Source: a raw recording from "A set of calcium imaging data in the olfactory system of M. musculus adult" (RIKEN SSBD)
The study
The authors use in vivo two-photon GCaMP imaging at several stages of the adult mouse olfactory system (sensory neuron cell bodies, their axon terminals in glomeruli, mitral/tufted cells) to compare activity during nasal airflow and during odors at several dilutions.

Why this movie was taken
It is one recording of an odor series, not picked for what it shows. The mouse is tracheotomized, with artificial sniffing at one cycle per 0.6 s (inferred). The field is olfactory bulb, mitral/tufted cells expressing GCaMP3 (brighter when calcium rises), probably their dendrites in glomeruli (inferred). Odor: ethyl hexanoate 1:100 (inferred from the file label) for 12 s; onset is not recorded, inferred at about 55 s from signal timing in sampled trials of the series. Both panels show the same 346 x 24 µm strip, 0.66 µm per displayed pixel. Top: fluorescence, lightly smoothed. Bottom: dF/F against the mean of 48-53 s, 4 µm blur: black no change, red to yellow to white increase, blue to cyan decrease. 293 frames, 0.096 s apart, each the mean of 3 scans, covering 48.0-75.9 s of an 81 s recording. No motion or bleaching correction; no breathing trace.

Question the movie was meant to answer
Does calcium in this strip change around the odor exposure or with the sniff cycle, and if so when and where?

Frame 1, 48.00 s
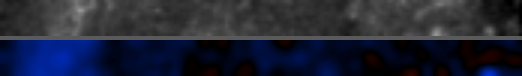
Mitral and tufted cells, the output neurons of the olfactory bulb, are probably being filmed here through their apical dendritic tufts. In the mouse, each of these cells usually sends one tuft into a single glomerulus, where sensory axons carrying the same odorant receptor release glutamate onto it. Periglomerular and short-axon cells shape that input locally, and granule cells inhibit the lateral dendrites deeper down. Depolarization and spiking let calcium in, and GCaMP3 brightens, though its slow decay blurs fast firing. Because sensory neurons can also respond to the mechanical push of airflow, sniffing alone can drive the bulb. The experiment asks how ethyl hexanoate, expected at about 55 s, adds to or reshapes that airflow-driven activity.

The tissue is now in its pre-odor state. Resting GCaMP3 fluorescence shows dense, poorly resolved neuropil with a few brighter processes and spots. A patch roughly 60 µm wide near one end, about the size of a glomerulus, sits below its own 48–53 s average, while the rest is close to baseline. Its calcium therefore probably fluctuates before odor, perhaps between sniff-driven rises or during a slower lull, but a small focus shift could also dim it, and one frame cannot separate these.

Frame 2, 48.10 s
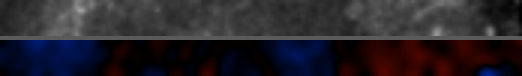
The strip is still in its pre-odor state, and no odor response can be identified yet. The glomerulus-sized patch near one end has come partway back toward its 48–53 s mean, while the neuropil toward the opposite end has edged slightly above its own. If these are real, the tufts could be entering a sniff-driven rise, since 0.1 s is about a sixth of the inferred cycle and GCaMP3 can begin to brighten that quickly.

A stretch beside that far zone has not joined in: it was a few percent below its mean in the first frame and still is. Its tufts may simply turn upward later in the cycle, as glomeruli with slower input would, but noise of this size is possible too. The small bright spots at the far end look slightly altered in shape, so a little tissue movement cannot be excluded. The partial recovery argues against a steady lull in the first patch, but only repetition at about 0.6 s would tie it to airflow.

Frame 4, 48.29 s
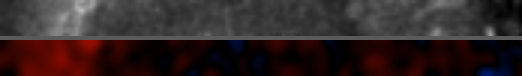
The mitral and tufted cell dendrites in the glomerulus-sized patch near one end are probably taking in calcium together, well before the expected odor. Their GCaMP3 signal has climbed in every frame so far, from about 13% below its 48–53 s mean to about 11% above it in 0.3 s, across roughly 60–70 µm that includes the brighter processes. A steady climb over half an inferred sniff cycle would fit sensory axons releasing glutamate in response to airflow, or a spontaneous burst shared by the tufts of one glomerulus. Either could be amplified locally by external tufted cells, but no single series this short can choose between them.

The rest of the strip changes by only a few percent, and not in step. The zone at the other end rose first, near 48.10 s, and is already easing, while the stretch beside it has only now come up past its mean. Such staggered timing makes a uniform brightness change unlikely and would suit glomeruli reached at different moments of one inhalation, although a local focus shift remains possible. A fall and second rise near 0.6 s would implicate sniffing.

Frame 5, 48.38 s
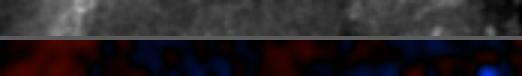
The tufts in the glomerulus-sized patch have begun to clear the calcium they gained, and their GCaMP3 signal has lost about half its excess in 0.1 s. Thin dendrites can pump and buffer calcium quickly, and GCaMP3 can follow at nearly this pace: in beating heart cells its signal decays in about 0.2 s (PMC4630588). Falling glutamate release between inhalations could therefore account for the drop.

The neuropil of the middle and the opposite end has slipped to about its mean or just below, while the stretch between them is still slightly raised, so the strip is not dimming as one. However, one small bright spot at the far end has dimmed sharply, which suggests that the tissue also moved a little there, perhaps with heartbeat or ventilation. The patch is still the most clearly raised area. An airflow-driven or spontaneous transient remains the simpler reading, but sniff coupling is not yet shown.

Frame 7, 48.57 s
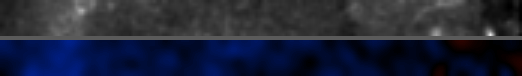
The tufts in the glomerulus-sized patch have gone from slightly raised to clearly below their 48–53 s mean, falling step by step over about 0.2 s. Their signal was also low at 48.00 s and peaked near 48.29 s, so one low-high-low swing took roughly 0.6 s, the inferred sniff cycle. This strengthens the airflow idea: sensory axons may release less glutamate between inhalations, letting the dendrites pump calcium out.

One swing does not establish a rhythm, though. Most of the neuropil along the strip has dimmed weakly too, and a bright spot near the opposite end has recovered its brightness, so the tissue may also have shifted in depth. The tracheotomized mouse's own breathing could move the brain at a similar pace. The patch dips deepest, by about 9%, which suits a local calcium component, but another rise near 48.9 s is needed, ideally without matching changes in structures such as the bright spots.

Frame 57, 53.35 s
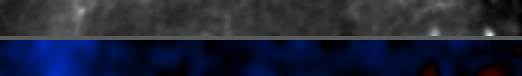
The mitral and tufted cell dendrites remain in a rhythmic pre-odor state, with no lasting calcium change in nearly five seconds. The glomerulus-sized patch has swung by roughly 10% either side of its mean in every cycle, and around 53 s it again goes from low, to a peak at 53.06 s, and back to low. That peak follows the one at 48.29 s by about 4.8 s, or eight cycles of 0.6 s, so the swing is repeatable and probably paced by artificial sniffing.

The rest of the neuropil swings at the same rate but only by 3–4%. The middle and the opposite end peak a little under 0.1 s before the patch, while the stretch beside the opposite zone peaks with it. Such staggering suits glomeruli receiving airflow-driven glutamate of different strength and delay; elsewhere, airflow alone drove sensory axons in about half of glomeruli (PMC13116878). Some movement may contribute, but the small bright spot at the far end flickers irregularly, without following the patch. Without a breathing trace, the pacemaker stays inferred.

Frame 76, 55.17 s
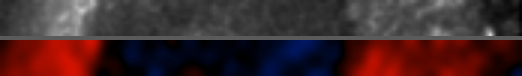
The mitral and tufted cell tufts have probably just begun responding to ethyl hexanoate. Within one frame, GCaMP3 rose well above its earlier swings in the glomerulus-sized patch and in a second zone roughly 90 µm wide toward the opposite end. The neuropil between them stayed near or slightly below baseline. Sharp borders suit separate glomeruli, whose sensory axons carry receptors sensitive to this odor. The near-simultaneous start suggests one inhalation delivered it to both, and external tufted cells may amplify the bursts.

The preceding cycle was ordinary: the patch was low at 54.59 s, rose modestly to 54.88 s, then fell slightly below baseline by 55.07 s. It should have been near its next low now, so this jump breaks the rhythm. The processes brighten largely in place, making displacement alone unlikely. The weak dip between the zones falls where the ordinary low of that neuropil's own cycle is due, so inhibition is not shown. Whether calcium stays raised over further sniffs will test the odor interpretation.

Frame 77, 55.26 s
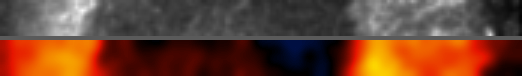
The mitral and tufted cell tufts in both zones are now being driven hard, and their calcium is still climbing steeply. GCaMP3 has risen much further in 0.1 s, far beyond any pre-odor swing, while the processes brighten largely in place. This makes tissue movement a poor explanation and strengthens the ethyl hexanoate reading. Sensory axons are probably still releasing glutamate within the same inhalation, with dendritic spiking opening voltage-gated calcium channels and NMDA receptors adding entry.

The wider zone started weaker overall but has caught up, and its edge facing the middle now shows the highest dF/F in the strip. Nearly its whole width has joined in, including the outer part that lagged, so it could be one large glomerulus or two neighbours.

Between the zones, the neuropil has risen only weakly, within earlier flicker and possibly from scattered light. The dip beside the wider zone has shrunk as drive grew, which gives no support for lateral inhibition there.

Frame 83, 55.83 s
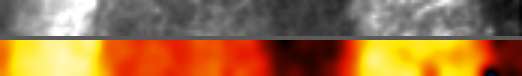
The ethyl hexanoate response has spread to a third domain, and the domains now differ in timing. The middle neuropil, about 105 µm wide, was almost silent at 55.26 s but rose steeply from 55.36 s, peaked near 55.55 s and has since lost part of its excess. My suggestion of scattered light there was wrong: its own texture brightens, and the strong response ends sharply at a roughly 50 µm stretch that rose only to about 15% and is now nearer baseline. The middle's 0.1–0.2 s lag suggests one or more glomeruli whose sensory axons reach threshold later in the same inhalation, perhaps through less sensitive receptors.

The first patch kept climbing and is holding near its peak, so its tufts probably have prolonged input. The wider zone peaked around 55.5 s, sagged by 55.74 s, and has just risen again, about 0.6 s after onset, as a second sniff would predict. Periglomerular inhibition may help curtail the middle's response, but falling drive would also do so.

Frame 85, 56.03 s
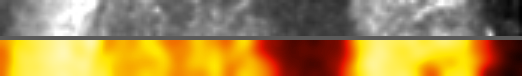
The mitral and tufted cell tufts are probably responding to a second odor-laden inhalation. In the middle domain, GCaMP3 crept up by 55.93 s, then jumped across nearly its full width by 56.03 s, roughly 0.6–0.7 s after its first steep rise. The wider zone had already turned upward at 55.83 s and reached its second crest at 55.93–56.03 s, so the middle again follows it by 0.1–0.2 s. A repeated lag suits glomeruli with slower or less sensitive input better than a chance delay, though two cycles are few.

The first patch barely changes, holding near its plateau at about 109%. A slow indicator is not the reason, because the wider zone shows each sniff with the same GCaMP3. Its sensory axons probably keep releasing glutamate between inhalations, or its indicator is near saturation.

The stretch between the middle and wider zones lifts only to about 14%, in time with the middle; scattered light or a weak response of its own could explain this. The re-drive argues against lasting inhibition of the middle, but brief periglomerular inhibition between sniffs remains possible.

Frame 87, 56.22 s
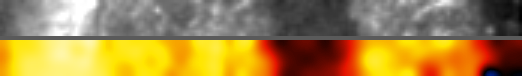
The second odor-driven calcium rise is now passing through the domains out of step. The tufts of the wider zone have passed their peak: GCaMP3 crested at 55.93–56.03 s, about 0.5–0.6 s after their first peak, eases by 56.12 s, then drops more clearly by 56.22 s. The middle domain instead climbs further and more evenly to 56.12 s, then roughly holds. Its delay therefore shows in the peak as well as the onset, as expected if its sensory axons release glutamate later in each inhalation.

The wider zone falls almost evenly, its inner and outer parts both losing just over a quarter of their excess in two frames. Such shared timing suits common input to one large glomerulus or to two neighbours. The small bright spot beside it dims in the same frame, so a little tissue displacement may add to the fall, but the pace is within reach of GCaMP3. Inhibition is not needed to explain it.

The first patch stays on its plateau, and the stretch between the other domains remains only weakly raised, so the odor response is still spatially selective.

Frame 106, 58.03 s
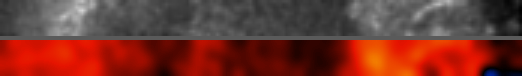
The mitral and tufted cell response is fading only about 3 s after it began, although ethyl hexanoate should still be flowing if the inferred 55 s onset is right. Compared with 56.22 s, roughly three sniff cycles earlier, GCaMP3 is much lower in all three domains. The small bright spot looks similarly displaced both times, so movement is unlikely to explain the loss.

The domains adapt differently. The middle has lost most of its excess and keeps only small crests, near 57.36 and 57.94 s, still 0.2 s behind the wider zone. The first patch falls from 107% to 29% in steps: its decline pauses near 56.6–56.9, 57.3–57.55 and 57.85 s onward, one sniff apart. Each inhalation therefore probably still brings its tufts some glutamate, but too little to reverse the fall. The wider zone is fully re-driven every cycle, most recently climbing from 57.55 s to a peak near 57.75 s.

Sensory neuron adaptation, vesicle depletion or periglomerular GABA acting on axon terminals could each weaken glutamate release. In mice given 30 s of odor, habituation of bulb responses was mainly peripheral (PMC4585128). Unequal fading favours glomerulus-specific adaptation, but a changing odor concentration cannot be excluded.

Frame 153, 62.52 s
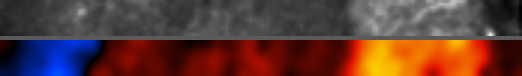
The first patch has gone from excitation to suppression while ethyl hexanoate is probably still present, and a fourth domain has been recruited. The patch's mitral and tufted cell tufts slid below their 48–53 s mean near 59.6 s and now sit about 14% below it. Their sniff-locked swing, about 9% in amplitude before odor, has shrunk to near 1%. Tissue movement would not stop with the odor, so the pre-odor swing was probably mostly calcium, and its loss means airflow drive is lost too. The suppression is deepest where that swing was largest. Adaptation or depolarization block of the sensory neurons could do this, as could sustained periglomerular inhibition. A sharp border against the raised middle makes uniform bleaching unlikely.

The stretch between the middle and wider zones, only weakly raised at first, climbed from about 59.5 s to crests of 28% by 61 s and pulses with every sniff, as strongly as the middle. Its tufts probably belong to a slowly recruited glomerulus, through building input or waning inhibition.

The wider zone follows each sniff, from a low near 62.33 s to a crest at 62.52 s, slightly weaker than at 58 s. The middle pulses at 15% on average, about 0.1 s later.

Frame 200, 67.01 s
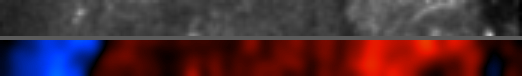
Three domains are still driven by each sniff near the inferred end of the odor, while the first patch remains suppressed. In the wider zone, mitral and tufted cell GCaMP3 falls to a low at 66.54 s, jumps by 66.63 s, peaks around 66.73–66.82 s and is falling again at 67.01 s. That low comes about 4.2 s, or seven cycles, after the one at 62.33 s. Lows and crests have both slipped, from 21 and 53% to 15 and 44%, especially in the outer part, so its axons probably adapt slowly and unevenly.

The late-recruited stretch has stayed active: its crests reached 28% again near 64.4 and 65.1 s, matching or passing the middle's, before easing to about 16%. It and the middle, which averages about 15%, trail the wider zone by roughly 0.1 s, so the delay seen at odor onset has persisted.

The first patch has sunk a little further, to about 19% below baseline, with almost no swing. Because its suppression outlasts many inhalations, a slow process such as sensory neuron block or sustained inhibition fits better than brief inhibition within a sniff, though focus drift could contribute. No odor-offset response is identifiable yet.

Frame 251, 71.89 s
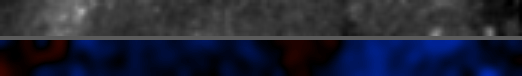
The system has left its odor state, and the domains have left it differently. In the wider zone, the last strong sniff-locked rise crested at 66.73 s; the next brought no rise, and GCaMP3 fell below its 48–53 s mean by about 67.6–67.8 s, where it has stayed, lately 7–9% down. Its axons have probably stopped receiving odor drive, and lingering adaptation, inhibition or slow bleaching may hold it low. The middle also lost its pulses and lies slightly below baseline.

The late-recruited stretch did the opposite: as its neighbours fell silent it reached 24% at 67.49 s, then pulsed with each sniff at shrinking height, 13–14% until about 69.4 s and 9% near 71.1 s. Release from inhibition by its neighbours, or sensitive receptors detecting residual odor, could explain this after-response.

The first patch lost over half its suppression between 67.2 and 68.3 s, sagged back, and from about 70.7 s climbed again, reaching just above baseline at 71.41 s with its sniff-locked swing restored. This reversal makes bleaching an unlikely main cause, and favours odor-dependent sensory neuron block or sustained inhibition. Its crests now come 0.2–0.3 s before those of the late stretch, whereas the two peaked together before odor.

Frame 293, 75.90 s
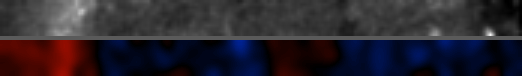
The first patch has rebounded past its pre-odor state: its mitral and tufted cell tufts stay above their 48–53 s mean through a whole cycle, even at the low near 75.42 s, where they are about 6% up. They climb to a peak of about 20% at 75.61 s and are falling by 75.90 s. That peak follows the one at 71.41 s by seven inferred cycles, so sniff-paced drive has returned on a raised calcium level that built up from about 72 s.

The swing has also kept its new timing. It now leads the faint swings elsewhere by 0.1–0.2 s, whereas before odor it peaked with or after them. Movement shared along the strip could hardly shift one domain alone, so this is probably a local change in calcium timing.

Sensory neurons recovering from adaptation or block may now respond more strongly, and so earlier, to airflow, or tufts may rebound as periglomerular inhibition wanes. Residual odor reaching the most sensitive axons is another possibility, and a slow local focus shift could add to the raised level.

The middle and wider zone remain weakly below baseline and the late-recruited stretch is back near its mean, so the rebound is confined to the domain that was most suppressed.

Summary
Mitral and tufted cells receive glutamate from sensory axons in glomeruli, and their GCaMP3 signal reports the resulting calcium. Before odor, the first patch swung by about 10% either side of its mean every 0.6 s, and the rest by 3–4%, probably from airflow-driven input. At 55.17 s calcium jumped in the first patch and the wider zone, and the middle followed from about 55.3 s. A roughly 50 µm stretch between the middle and wider zone rose only to about 15% at first.

The domains then diverged. The first patch plateaued near 109%, fell in sniff-spaced steps, crossed baseline near 59.6 s and sank to about 20% below it by 67.2 s. The middle settled near 15%. The wider zone pulsed with every sniff while its mean fell by about half. The 50 µm stretch was recruited late, pulsing up to 28% from about 61 s. At offset the wider zone and middle dropped slightly below baseline, the late stretch went on pulsing for about 4 s after a 24% crest at 67.49 s, and the first patch recovered in two stages, ending above baseline. Sensory adaptation or block and periglomerular inhibition are plausible causes, but neither was measured.

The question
Calcium clearly changes around the odor: four domains respond from 55.17 s with different delays, and the wider zone returns to baseline by about 67.6 s. The roughly 12 s response matches the stated exposure, although onset was inferred from similar signals, so this is not independent proof of valve timing.

Calcium also changes with a 0.6 s rhythm, before, during and after odor. The middle and late stretch trail the wider zone by roughly 0.1 s throughout the odor. Movement is unlikely to make most of the first patch's swing, because it almost vanished during suppression and returned with a different phase from its neighbours. Without a breathing trace, the link to the artificial sniff rests on the matching period. A second trial of the same odor in this field repeats the main sequence, but two trials still say little about variability.

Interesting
1. The first patch reversed from strong excitation to suppression during odor, then rebounded, and its airflow swing returned about 0.2 s earlier relative to the other domains. Both features repeat in the second trial, so I am fairly confident of them, less so of the cause. Sensory neuron block, or inhibition that later wanes, could explain them. Imaging axon terminals and tufts together across dilutions, with GABA receptors blocked, would help separate these.

2. The stretch between the middle and wider zone was recruited seconds after onset and outlasted the odor here. In the second trial late recruitment was stronger and earlier, with crests over 60% near 59–60 s, but without clear after-pulses. Slowly waning inhibition from neighbours, or receptors that respond better as drive changes, are guesses. I am confident of the late recruitment, less of the after-response. More trials at lower concentrations would test it.

3. In the wider zone, pulsing survived as mean calcium fell, so each sniff modulated a larger share of the signal. Partial adaptation may restore room for each inhalation to be seen, or early indicator saturation may have hidden it. A lower-affinity indicator and changed sniff rates would test this.

